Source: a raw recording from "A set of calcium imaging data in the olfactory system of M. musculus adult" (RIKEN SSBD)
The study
The collection holds in vivo two-photon GCaMP recordings from sensory neuron cell bodies, their axon terminals in glomeruli, and mitral/tufted cells. It was made to compare activity during nasal airflow (natural breathing, artificial sniffing or continuous flow) and during odors at several dilutions.

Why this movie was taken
It is one trial of a concentration series that includes other dilutions, a valeraldehyde mixture and a blank. A tracheotomized living mouse receives artificial sniffing, one cycle per 0.6 s (inferred). The odor is a mixture containing benzaldehyde at 1:8100 (read from the file label; proportions unknown). GCaMP3 reports calcium in mitral/tufted cells (dendrites in glomeruli, inferred). Both panels show the same 509 x 24 µm strip. Top, gray: fluorescence, lightly smoothed. Bottom: dF/F against the mean of 48-53 s, blurred by 4 µm: black no change, red +30%, yellow +80%, white +150% or more, blue -25%, cyan -50%. There are 207 frames, 0.106 s apart, each the mean of 3 scans, covering 48.0-69.8 s of a 73 s recording. Stimulus times were not recorded; odor onset at about 55 s is inferred from sampled trials of the series. There is no motion or bleaching correction, so movement or focus shifts can mimic signal changes.

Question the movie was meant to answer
Does mitral/tufted cell calcium change along this strip during the sniffing and odor period at this dilution, and if so where, when and in which direction?

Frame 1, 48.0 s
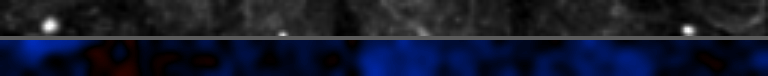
This strip crosses the surface of the olfactory bulb, where each glomerulus gathers axons from sensory neurons expressing the same odorant receptor. The axons release glutamate onto the apical dendritic tufts of mitral and tufted cells, which carry the signal to cortex, while periglomerular and short-axon cells inhibit and scale that input. GCaMP3 reports calcium entering the mitral/tufted dendrites through synaptic receptors and voltage-gated channels, slower than the spikes themselves. In other work, airflow alone drives sensory axons in roughly half of glomeruli, partly because olfactory sensory neurons respond to mechanical stimulation [PMC13116878], so sniffing may set a rhythm on which odor adds excitation or inhibition. The experiment asks which glomeruli do this with dilute benzaldehyde mixture.

The strip is now in its pre-odor state. Patches of faintly fibrous neuropil separated by darker gaps are probably neighboring glomeruli, and the few compact bright bodies, about 10 µm or less across, may be juxtaglomerular cell bodies. Calcium is near or modestly below the baseline mean, with the clearest deficit, only about a tenth, in a central patch about 50 µm wide, the scale of one glomerulus. That mean averages several sniff cycles, so this could simply be a trough between sniffs, or a focus shift; one frame cannot show inhibition.

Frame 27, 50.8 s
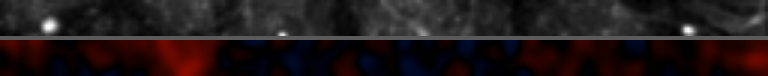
The mitral/tufted dendrites are still in their pre-odor state, but their calcium already moves with a rhythm of about 0.6 s, the inferred sniff cycle. The central patch swings between roughly 10% below and 10% above baseline, peaking near 48.4, 49.0, 49.6 and 50.1 s, so its deficit at 48.0 s was one trough of this rhythm and not inhibition. Neuropil elsewhere rises and falls more weakly at the same rate. Each inhalation probably draws a little glutamate from sensory axons, through airflow or traces of ambient odor.

Now one patch of neuropil about 40 µm wide, among the lowest at 49.8 s, stands roughly 10-15% above baseline while the central neuropil stays flat at what should be its peak. The rise stops near the patch's darker border, which would fit a single glomerulus receiving its own input, but a swing this small in one cycle could be noise. The bright cell bodies hold position to within about 0.1 µm at the sniff rate and keep their brightness, so tissue movement is a poor explanation for the rhythm. Any odor response must exceed or outlast these swings.

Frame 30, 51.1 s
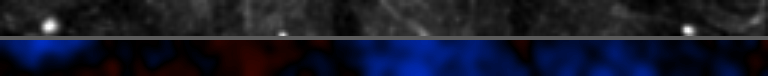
The mitral/tufted dendrites are still in their pre-odor state, and calcium in the central neuropil is falling into the next trough of its rhythm. This patch, roughly 100 µm wide, sinks from baseline to about 10-15% below it, deepening steadily over 0.3 s, which makes single-frame noise unlikely. The drop stops near the darker gaps on either side, and neuropil beyond one gap falls more weakly, so one or more neighboring glomeruli may share a trough. It comes about 0.6 s after the previous one.

The 40 µm patch that was raised at 50.8 s returns to baseline, so its rise was brief, while the adjacent neuropil becomes slightly positive. Glomeruli therefore do not move exactly in step. A likely cause is calcium clearance and GCaMP3 decay after a sniff-driven or spontaneous input ends. Because the baseline averages peaks and troughs, falling below it does not require inhibition, though periglomerular inhibition could contribute. The oblique fiber and cell bodies stay in place, but a small focus shift remains possible.

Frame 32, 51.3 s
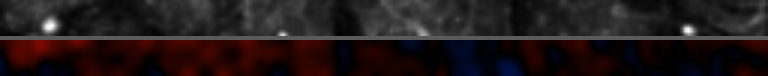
The mitral/tufted dendrites are coming out of the trough: within about 0.2 s the central neuropil climbs from about 12% below baseline to nearly zero, leaving only a small deficit toward one side. Such a quick return shows that the dip was transient rather than lasting suppression.

The recovery is staggered. The neuropil across the gap on one side reaches baseline within 0.1 s, while the central patch still lags, with its deficit ending near its darker borders. On the other side, roughly 200 µm of neuropil rises only about 5% above baseline, including an end patch that had also been low.

Renewed glutamate input from sensory axons, probably during the next sniff, could raise dendritic calcium in several glomeruli with different delays. However, a rise this weak and broad could also come from tissue pulsation or a focus shift, even though cell bodies and fiber stay in place. No odor-like response has appeared.

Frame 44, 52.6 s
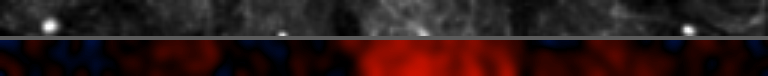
The mitral/tufted dendrites in the central neuropil now produce their strongest calcium rise so far, before the inferred odor onset. After small, mostly strip-wide swings, this roughly 100 µm patch goes from about 5-10% below baseline at 52.2-52.3 s to about 15-20% above it at 52.6 s. The rise fills the patch and stops near the darker gaps, while neighboring neuropil changes only weakly. That boundary, with the fiber and cell bodies staying in place, favors synchronous input to one large glomerulus or a few adjacent ones over a uniform focus shift.

Sensory axons probably released a burst of glutamate here, depolarizing the tufts and letting calcium in; lateral excitation among the dendrites could synchronize it. The small positive phases at 51.3 and 51.9 s and this larger one lie about 0.6 s apart, which fits the sniff cycle. Airflow is therefore a plausible driver, but the weaker phases extend beyond the patch and could include tissue pulsation. Spontaneous activity also remains possible.

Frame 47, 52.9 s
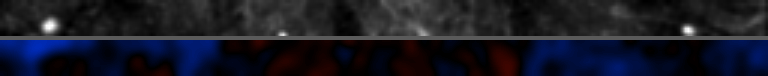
The mitral/tufted dendrites in the central neuropil end their calcium burst almost as fast as it rose. The signal falls stepwise from about 20% above baseline to near zero within 0.3 s, across the whole patch at once and with no spread past its borders. Input from sensory axons has probably stopped or weakened, so the tufts repolarize, calcium channels close, and pumps and exchangers clear the ion. A brief event of about one sniff's length fits airflow-driven or spontaneous drive better than sustained excitation.

Meanwhile, neuropil on both sides drops to roughly 5-10% below baseline, the outer parts most clearly. Swings of this size accompanied earlier cycles, so an ordinary sniff trough explains them; lateral inhibition from the active glomerulus through short-axon and periglomerular cells could add to it but is not needed. Because the decline is widespread, and the central fall is quick for GCaMP3, tissue pulsation or a focus shift may contribute slightly.

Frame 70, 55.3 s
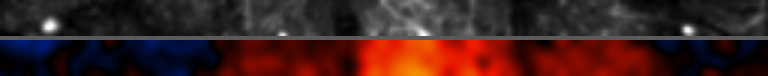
The mitral/tufted dendrites in the central neuropil now produce a burst that may open the odor response. From 52.9 s the center only swung with the sniff rhythm, between about 10% below and 13% above baseline. Between 55.2 and 55.3 s calcium jumps within one frame from slightly below baseline to 25-45% above it across the roughly 100 µm patch, exceeding the 52.6 s burst.

Sensory axons probably release glutamate here, depolarizing the tufts and opening calcium channels. The oblique fiber brightens with the patch, so it may be an active dendrite. The response falls off sharply at the darker gaps, while cell bodies elsewhere hold their brightness, which argues against a focus shift.

The timing matches the inferred odor onset, but that does not make odor the cause: in a blank trial of the same strip, this patch gives a single similar burst, to about 50%, at the equivalent moment. A change in airflow when the valve opens, or trace odor in the line, could therefore drive it. Neuropil on one side had already risen to about 15% by 55.0-55.1 s, and on the other only about 10% now.

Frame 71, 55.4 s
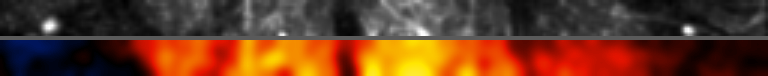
The mixture now recruits more glomeruli. Within about 0.1 s, mitral/tufted dendrites in the neuropil across the darker gap, a stretch about 130 µm wide, jump to roughly 40-60% above baseline. Its outer half was at or slightly below baseline at 55.3 s, so that small deficit did not mark suppression. The central patch climbs further, to about 45-75%, while the neuropil on its other side reaches only about 20-30%.

This flank gives the best evidence for odor: its rise far exceeds every pre-odor swing, and in a blank trial of the same strip it does not respond at all, whereas the center does. The gap brightens far less and the strip's flank-side end stays slightly below baseline, which argues against a focus shift as the main cause.

The center leads the bulk of this flank by about one frame, though the flank's inner half had begun to rise at 55.3 s. Sensory axons with different receptors probably reach firing threshold at different times within the same sniff, each triggering glutamate release and calcium entry in its own glomerulus. Lateral excitation could contribute, but no wavefront is resolved. Whether the response outlasts one sniff remains open.

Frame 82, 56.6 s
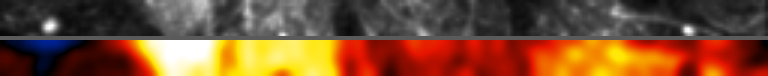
The odor response now outlasts two sniffs, and mitral/tufted dendrites of different glomeruli follow separate time courses. The central patch fades from about 70% above baseline to under 30% by 56.0 s, then rebounds only to about 40% at 56.2 s. The flank across the gap keeps climbing. It divides at a narrow darker strip into an outer domain reaching about 140% and an inner one near 110%, so it probably holds at least two glomeruli.

The flank's inner domain peaks at 55.8 and 56.5 s and halves between, as sniff-locked glutamate release would produce; the outer domain dips less and peaks about 0.1 s later. The center rises while the inner flank falls, and neuropil on the other side climbs late, to about 70% at 56.3 s, including a fine process that is probably a dendrite. These offset phases argue against a shared focus shift.

Odor affinity and arrival time probably set these differences; axon adaptation or periglomerular inhibition could trim the center. In a blank trial the late neuropil also rises, to about 40%, so part of its signal need not be odor. The flank-side end's slight deficit predates odor and shows no odor-evoked inhibition.

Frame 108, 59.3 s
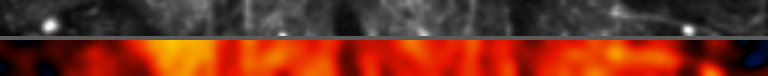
The mitral/tufted dendrites keep responding, in a steady 0.6 s rhythm that probably follows each sniff, and the outer flank is weakening. The flank's two domains peak near 57.1, 57.7, 58.4 and 59.0 s and fall between, the inner one to about half its peak. The center peaks instead near 56.9, 57.4, 58.0, 58.6 and 59.1 s, about 0.2-0.3 s behind the inner flank. The glomeruli therefore receive glutamate at different, repeatable delays within one sniff, as other work shows for inhalation-linked glutamate transients onto these dendrites [PMC8059884].

From one sniff to the next, outer-domain peaks decline from about 137% to 100%, while inner-domain peaks slip only from about 98% to 83%, so decline is not shared equally. The center's peaks stay near 45-55%. Axon adaptation or presynaptic inhibition in the most strongly driven glomerulus could reduce its glutamate release; a general loss of odor would weaken all domains more alike. The small deficits at the strip's ends come and go with the same rhythm, so sustained inhibition remains unsupported.

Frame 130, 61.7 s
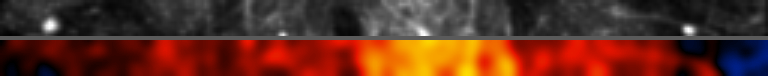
The odor response is shifting from the flank glomeruli to the central patch while keeping its sniff-like rhythm. In the flank, mitral/tufted dendrites still climb to about 80% above baseline at 60.1-60.2 s, when the center troughs near 25%. Outer-domain peaks then shrink from about 93% at 59.6 s to 78% at 60.7 s and 55% at 61.2-61.4 s, after which calcium drops straight to about 20% by 61.7 s. The center's peaks grow, from about 50% at 59.8 s to 65% at 61.6 s, including its oblique fiber.

Moments 59.3, 60.5 and 61.7 s share one phase of the 0.6 s cycle. At these times the outer flank falls from about 60% to 40% and then 20%, while the center rises from about 30% to 50% and then nearly 60%, so this is a real shift and not sampling of a fixed rhythm.

Adapting axons or odor clearance could reduce glutamate release onto the flank; reduced lateral inhibition could let the center grow. Stable cell bodies and opposed changes argue against a shared focus shift. The strip's end beyond the center dips about 5-10%, as it did before odor, so sustained inhibition is still unsupported.

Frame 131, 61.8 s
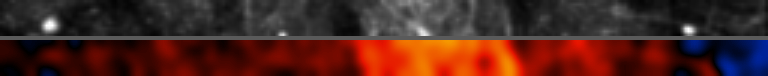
The mitral/tufted dendrites lose calcium on both sides of the gap within 0.1 s, but probably for different reasons. The central patch, just past its peak at 61.6 s, slips from about 55-60% to about 40% above baseline, the ordinary falling phase of its sniff cycle. Its edge beside the gap falls furthest, to around 35%, perhaps because two glomeruli or dendritic groups here decline at different rates. The flank across the gap halves from roughly 20% to 10-12%, at a phase when each earlier sniff had begun to lift it; one cycle ago it stood near 40%.

In the center, sensory axons have probably paused glutamate release between sniffs, letting the tufts repolarize and clear calcium. The flank's missing upstroke suggests instead that its drive has largely stopped, most simply because the odor is ending, although its axons may also have adapted. One frame cannot separate these. Because the drop is shared and quick for GCaMP3, slight tissue pulsation may also contribute, although the fiber and cell bodies hold position. The end beyond the center stays about 10% low, little changed.

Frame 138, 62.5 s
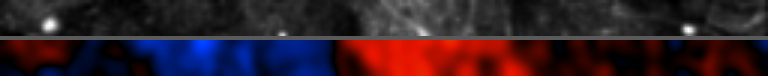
The flank across the gap, which gave the largest odor response, now crosses from excitation to below baseline, while the central glomerulus still follows what is probably another sniff. Calcium in the flank's mitral/tufted dendrites falls from about 10% above baseline to near zero by 62.0 s, then to roughly 10-15% below it at 62.5 s. No rebound appears over a full 0.6 s cycle, so its sniff-driven input has stopped. The deficit fills the same 130 µm that was excited, and the cell bodies hold steady, favoring physiology over a focus shift. A blank trial shows no such deficit here at this time, which argues against slow drift or bleaching.

The baseline includes ongoing activity, so adapted axons or presynaptic inhibition could withhold even that drive. Periglomerular GABA or a dendritic afterhyperpolarization could also lower calcium.

The center instead recovers to about 55% at 62.2 s, then halves to below 30% as the neuropil on its other side approaches baseline. Neuropil at the flank-side end rises briefly, to about 15% at 62.1 s; the opposite end merely fluctuates.

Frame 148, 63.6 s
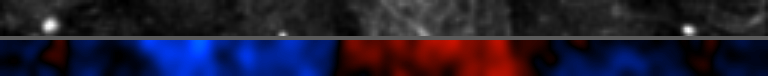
The central glomerulus keeps responding to what is probably each sniff, but its odor response is fading, while the flank across the gap settles into lasting suppression. Calcium in the central mitral/tufted dendrites peaks near 50% above baseline at 62.7 s, drops to about 16% at 63.1 s, recovers only to about 30% by 63.3 s and sinks to 10-15% at 63.6 s. These peaks and troughs lie about 0.6 s apart, supporting sniff-locked glutamate release that weakens as odor clears or axons adapt.

The flank goes from about 10-15% to 15-20% below baseline through nearly two such cycles, and its pre-odor rhythm has almost vanished, as expected if sensory axons no longer deliver even their sniff-linked glutamate. Its outer domain, which had the strongest excitation, is now the lowest. Adapted sensory axons or presynaptic inhibition would explain both features; a dendritic afterhyperpolarization would lower calcium but need not remove the rhythm. Inhibition from the still-active center is also possible, but the flank does not recover as the center weakens.

Neuropil on the center's other side slips from about 10% above to 5% below baseline by 63.6 s, which could still be a sniff trough.

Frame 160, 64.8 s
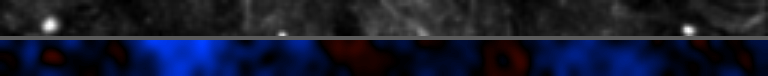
The central glomerulus has lost most of its odor-evoked excitation and now makes smaller, probably sniff-locked swings. Calcium in its mitral/tufted dendrites rises to about 25% above baseline at 64.0 s, falls to about 10% at 64.2 s, recovers only to 15-20% around 64.4-64.5 s and ends near zero at 64.8 s. The 63.0, 63.6, 64.2 and 64.8 s troughs, 0.6 s apart, strengthen the case for rhythmic glutamate release, with swings now about as large as the pre-odor ones but mostly still above baseline. Odor clearance or axon adaptation could explain this.

The flank's outer domain stays about 20% below baseline throughout, whereas its inner domain eases from about 14% to 5% below. The more strongly excited domain thus recovers more slowly, which fits local adaptation or presynaptic inhibition better than inhibition from the weakening center.

Neuropil on the center's other side returns to slightly positive by 64.0 s before dipping 5-10% again, so its earlier deficit was probably a trough.

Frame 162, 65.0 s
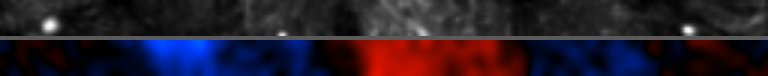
The central glomerulus responds again, probably on the next sniff: calcium in its mitral/tufted dendrites climbs from near zero to about 12% above baseline in 0.1 s and to about 20-25% by 65.0 s. The rise starts more strongly toward the gap, then fills the patch and stops at its darker borders. It comes about 0.6 s after the 64.4-64.5 s peak and slightly exceeds it.

This peak is close to the strongest pre-odor burst, at 52.6 s, so sensory axons may now be releasing glutamate largely in response to airflow, although residual odor could still contribute; most pre-odor cycles peaked lower.

The flank barely joins in: its outer domain stays about 20% below baseline and its inner one about 5% below. That contrast argues against a shared focus shift and fits local adaptation or presynaptic inhibition. Inhibition from the center is not ruled out, but the flank does not deepen as the center rises.

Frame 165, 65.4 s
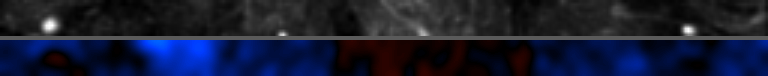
The central glomerulus ends another probable sniff cycle. Calcium in its mitral/tufted dendrites falls from about 20% above baseline to roughly 3% within 0.3 s, across the whole patch and most steeply after 65.1 s. This trough comes about 0.6 s after the one at 64.8 s, as expected if sensory axons pause glutamate release, letting the tufts repolarize and clear calcium.

The center's recent swings run from about zero to 20-25% above baseline, whereas its pre-odor troughs reached about 10% below. Some odor-related excitation may therefore remain, so the 65.0 s peak was not necessarily driven by airflow alone. A blank trial supports this: at the same time its center lies slightly below baseline.

The flank's outer domain stays about 20% below baseline, and the inner one slips to just under 10% below, so suppression has not lifted. Neuropil on the center's other side and the end beyond it also drift to roughly 7% below. Such a shared, small decline could be a sniff trough or tissue pulsation, and does not show new inhibition.

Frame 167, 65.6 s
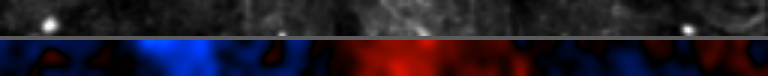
The central glomerulus begins another probable sniff response. Calcium in its mitral/tufted dendrites stays about 5% above baseline until 65.5 s, then jumps to roughly 20% by 65.6 s on the side nearer the gap, including the oblique fiber, and to less than 10% on the other side. This comes close to 0.6 s after the 65.0 s peak and is already nearly as large, so the center's drive has stopped shrinking from cycle to cycle. Sensory axons probably release synchronized glutamate with each inhalation, driven by airflow, leftover odor or both.

Neuropil beyond the center rises from about 7% below baseline to near zero, and the end beyond it becomes slightly positive, so the shared decline at 65.4 s was a passing trough, from sniffing or tissue pulsation.

The flank's outer domain alone remains about 20% below baseline. This deep deficit is about 50 µm wide, the scale of one glomerulus, and ignores the rhythm that lifts its neighbors. That fits adapted axons or presynaptic inhibition blocking its input, although a dendritic afterhyperpolarization remains possible.

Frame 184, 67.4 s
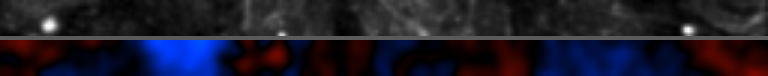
The central glomerulus loses the rest of its excitation, while the flank's outer domain stays suppressed. Calcium in the central mitral/tufted dendrites peaks near 24% above baseline at 65.7 s, reaches zero at 66.0 s, recovers to about 19% at 66.3 s, then peaks only near 10% around 66.9-67.0 s, stronger on its side away from the gap, and dips slightly below zero at 67.3 s. The rhythm therefore persists, but each sniff now brings less, probably as residual odor cleared or axons released less glutamate.

The flank's inner domain now alternates between about 5-10% below and slightly above baseline, peaking near 66.2, 66.8 and 67.3 s. Its rhythm, nearly absent after the odor, has returned to pre-odor size, so sniff-linked glutamate release onto these dendrites has probably resumed. The strip's ends swing at the same rate, so tissue pulsation may contribute. The outer domain stays about 20% below with no rhythm and no recovery, even as the center goes quiet. That further weakens inhibition from the center as the cause in this trial and favors a local one, such as lasting adaptation or presynaptic inhibition.

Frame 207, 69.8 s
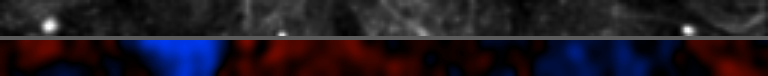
The mitral/tufted dendrites settle into a post-odor state in which most glomeruli are back near baseline with their sniff-like rhythm, but the flank's outer domain stays suppressed. That domain holds about 17-20% below baseline with almost no rhythm; the flank has now been below for over 7 s there, roughly twelve sniffs. The center dips about 10% below at 67.8 s and rises about 9% above at 69.3 s, like its pre-odor swings, so its odor-driven input has probably ended.

The inner domain is active again, peaking every 0.6 s and reaching about 13% at 69.1-69.2 s. Neuropil beyond the center stays mostly 0-10% below baseline, a shift no larger than the few percent some regions drift in a blank trial.

The mixture thus excited several glomeruli, and the most strongly driven one then fell lowest. The blank shows no outer-domain deficit, so drift is unlikely. Prolonged axon adaptation or presynaptic inhibition is the likeliest cause, and in other work calcium suppression in these dendrites nearly always came with reduced glutamate input [PMC8059884]. A long afterhyperpolarization remains possible; the recording ends before recovery.

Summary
In each olfactory bulb glomerulus, sensory axons release glutamate onto mitral/tufted dendrites, whose calcium GCaMP3 reports, while periglomerular and short-axon cells scale that input. Before odor, the dendrites already swung by about 5-10% every 0.6 s, probably with each sniff; the largest rise was about 20% in the central patch at 52.6 s. At 55.3 s calcium jumped in the center and at 55.4 s across the gap in the flank. The flank's outer domain reached about 140% at 56.0-56.7 s, and neuropil beyond the center rose later. All followed the 0.6 s rhythm, with the center about 0.2-0.25 s behind the inner flank. Outer-flank peaks shrank sniff by sniff while the center's grew. After its last peak at 61.2-61.4 s the flank missed its next sniff and by 62.5 s was below baseline. The center declined through smaller cycles, back to pre-odor swings by 67.4 s. The flank's inner domain recovered its level and rhythm, but its outer domain stayed about 20% low, almost without rhythm, to 69.8 s. Axon adaptation or presynaptic inhibition probably explains this.

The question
Mostly yes. Calcium rises beyond every pre-odor swing from 55.3-55.4 s, strongest in the flank, lasting about 6 s there and longer in the center. The flank then falls below baseline from about 62.2 s, and its outer domain stays there. A blank trial of the same strip separates the causes. The flank does not respond in the blank and shows no later deficit, so both its changes belong to the odor. The center, however, gives one burst to about 50% at stimulus time in the blank, and neuropil beyond it rises to about 40% and decays, so their first or partial responses may come from an airflow change or trace odor; the center's later excitation (about 40% against 5%) is mainly odor. The strip's ends swing but show no clear inhibition. Cell bodies hold position and brightness, so movement explains little. Onset and offset were not recorded, this is one trial, and without a sniff trace locking to sniffs rests on the 0.6 s period, present in every main region and in the blank.

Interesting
1. The most strongly excited domain fell lowest, stayed low for over 7 s and lost its sniff rhythm, as if even its ongoing input had stopped. Confidence is high for the deficit, moderate for lost input. In trials at 1:300 and 1:100 the flank's response collapsed within a few seconds, during odor, while the center was strongly active, and the outer domain reached a similar floor near -20%. At 1:100 the inner domain also fell to about -17% and stayed there, although its peak was smaller than here. So dendritic excitation alone does not predict suppression; stronger receptor drive with axon adaptation, or inhibition from other glomeruli, fits better. Peripheral adaptation explains habituation after long odor exposure in other work [PMC4585128]. Imaging axon terminals and dendrites together, with and without GABA-B or D2 receptor blockers, would test this.

2. Dominance moved from flank to center between about 59.3 and 61.7 s at matched phases of the cycle. Adaptation in the flank could have released the center from lateral inhibition. Confidence is high for the shift in this trial and low for the mechanism. Repeated trials, single odorants and silencing of short-axon cells would test it.

3. During odor the center peaked about 0.2-0.25 s after the inner flank in each cycle, so glomeruli may carry odor information in timing. Confidence is fairly high for the delay and low for its use. Recorded airflow and varied sniff rates would show whether delay follows sniff phase or odor arrival.

